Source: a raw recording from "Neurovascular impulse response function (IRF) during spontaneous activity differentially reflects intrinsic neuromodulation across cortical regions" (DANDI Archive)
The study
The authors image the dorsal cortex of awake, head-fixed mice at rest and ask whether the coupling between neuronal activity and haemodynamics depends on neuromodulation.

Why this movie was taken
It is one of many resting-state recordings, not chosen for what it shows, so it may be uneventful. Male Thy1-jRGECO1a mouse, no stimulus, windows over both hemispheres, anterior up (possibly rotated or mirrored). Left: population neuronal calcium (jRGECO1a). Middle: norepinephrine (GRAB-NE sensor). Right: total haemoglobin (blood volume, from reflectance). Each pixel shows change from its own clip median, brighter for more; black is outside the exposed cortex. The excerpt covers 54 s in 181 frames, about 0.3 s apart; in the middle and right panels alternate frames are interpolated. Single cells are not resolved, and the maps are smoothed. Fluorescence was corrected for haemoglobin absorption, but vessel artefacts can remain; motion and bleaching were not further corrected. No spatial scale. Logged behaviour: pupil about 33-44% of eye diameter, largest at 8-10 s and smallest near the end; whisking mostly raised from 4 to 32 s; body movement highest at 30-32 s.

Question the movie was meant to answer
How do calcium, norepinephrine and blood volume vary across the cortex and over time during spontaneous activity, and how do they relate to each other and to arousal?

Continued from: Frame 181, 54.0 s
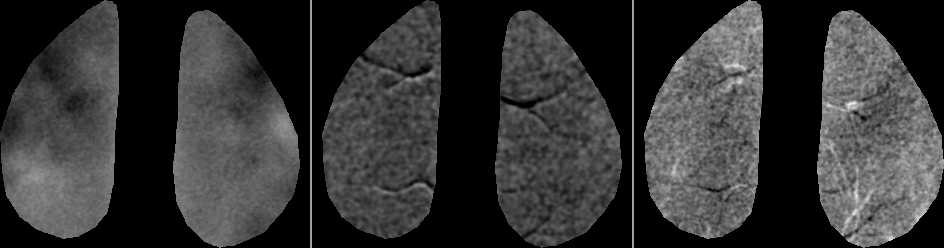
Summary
Pyramidal neurons in linked cortical fields activate briefly. Local activity can dilate vessels, while locus coeruleus axons supply norepinephrine that can alter excitability and constrict vessels. Here calcium was fast and regional. A bilateral mid-cortical arc fired at about 7, 8.7, 10.5, 12.6, 17.4, 19.2, 20.7, 21.6, 31.5, 48.6 and 50.1 s, weaker in frontal cortex. All of these bursts fell in 2 s bins of raised whisking and body movement, and mean calcium followed movement closely (r about 0.9). Between them, smaller lateral, anterolateral and medial fields took turns, especially from about 33 to 47 s when the mouse was quiet.

Blood volume had two parts. Most of its change swept both hemispheres within a second without a matching calcium pattern. Once that shared part is removed, blood volume in most regions follows local calcium by about 0.6-1.2 s (r up to about 0.7). A local and a global component, the latter linked to pupil, is also reported in mouse visual cortex (PMC4922613).

Norepinephrine varied as one cortex-wide signal. Its clearest rises were a plateau from 8.4 to 13.2 s, starting near the pupil maximum, and another from 31.8 to 33.6 s after peak movement. It was mostly low after 34 s. One-sample jumps (21.0, 28.8, 36.0, 45.6, 52.2 s) are no larger than the scatter seen with a mutant sensor and are not good evidence of release. The rings mark fixed sites, probably of unusual sensor expression; the vessel lines are probably artefacts.

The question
The movie answers much of it. Calcium varies by region and within fractions of a second, norepinephrine is nearly uniform (about 96% shared between regions), and blood volume combines a small regional part that tracks calcium with large global swings that do not. Local coupling is visible by eye at 7.8, 11.4, 19.8, 31.8, 43.8 and 46.2 s. Calcium relates to movement, and norepinephrine to pupil (r about 0.6 after removing slow drift) and to movement in the preceding two seconds, though bleaching may deepen its late low. Norepinephrine opposes blood volume only weakly (r about -0.15), no more than the mutant sensor does in another animal, so constriction is not demonstrated. Regional coupling was about equally strong in the higher- and lower-norepinephrine halves of the clip; one short clip cannot settle whether norepinephrine changes coupling.

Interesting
1. A compact lateral hot spot recurs with the arc at about 17.4, 21.6, 48.3-48.6 and 50.4 s, in one hemisphere, each time in bins of raised movement. It may be a body-part field of a sensorimotor circuit. Recurrence is fairly certain, the body part is not. Test: cluster burst maps across sessions, register them to an atlas and compare them with limb and face video.

2. Small medial calcium spots appear together in both hemispheres at 17.4 and 45.6 s and covary across the clip, whereas lateral fields are least matched and bursts can end separately (48.9-49.5 s). Callosal recruitment with local termination could explain this. I am moderately sure of the pattern and unsure of the mechanism. Test: silence one field or callosal axons, and image inhibitory neurons.

3. Large, uniform blood-volume jumps at 16.2, 40.2 and 51.0 s last about one sample and follow neither calcium nor norepinephrine. They could be pressure changes, motion, or breathing or heartbeat aliased by slow sampling. The late peaks show no reliable rhythm. Confidence in the cause is low. Test: full-rate data with respiration, ECG and blood pressure recorded.

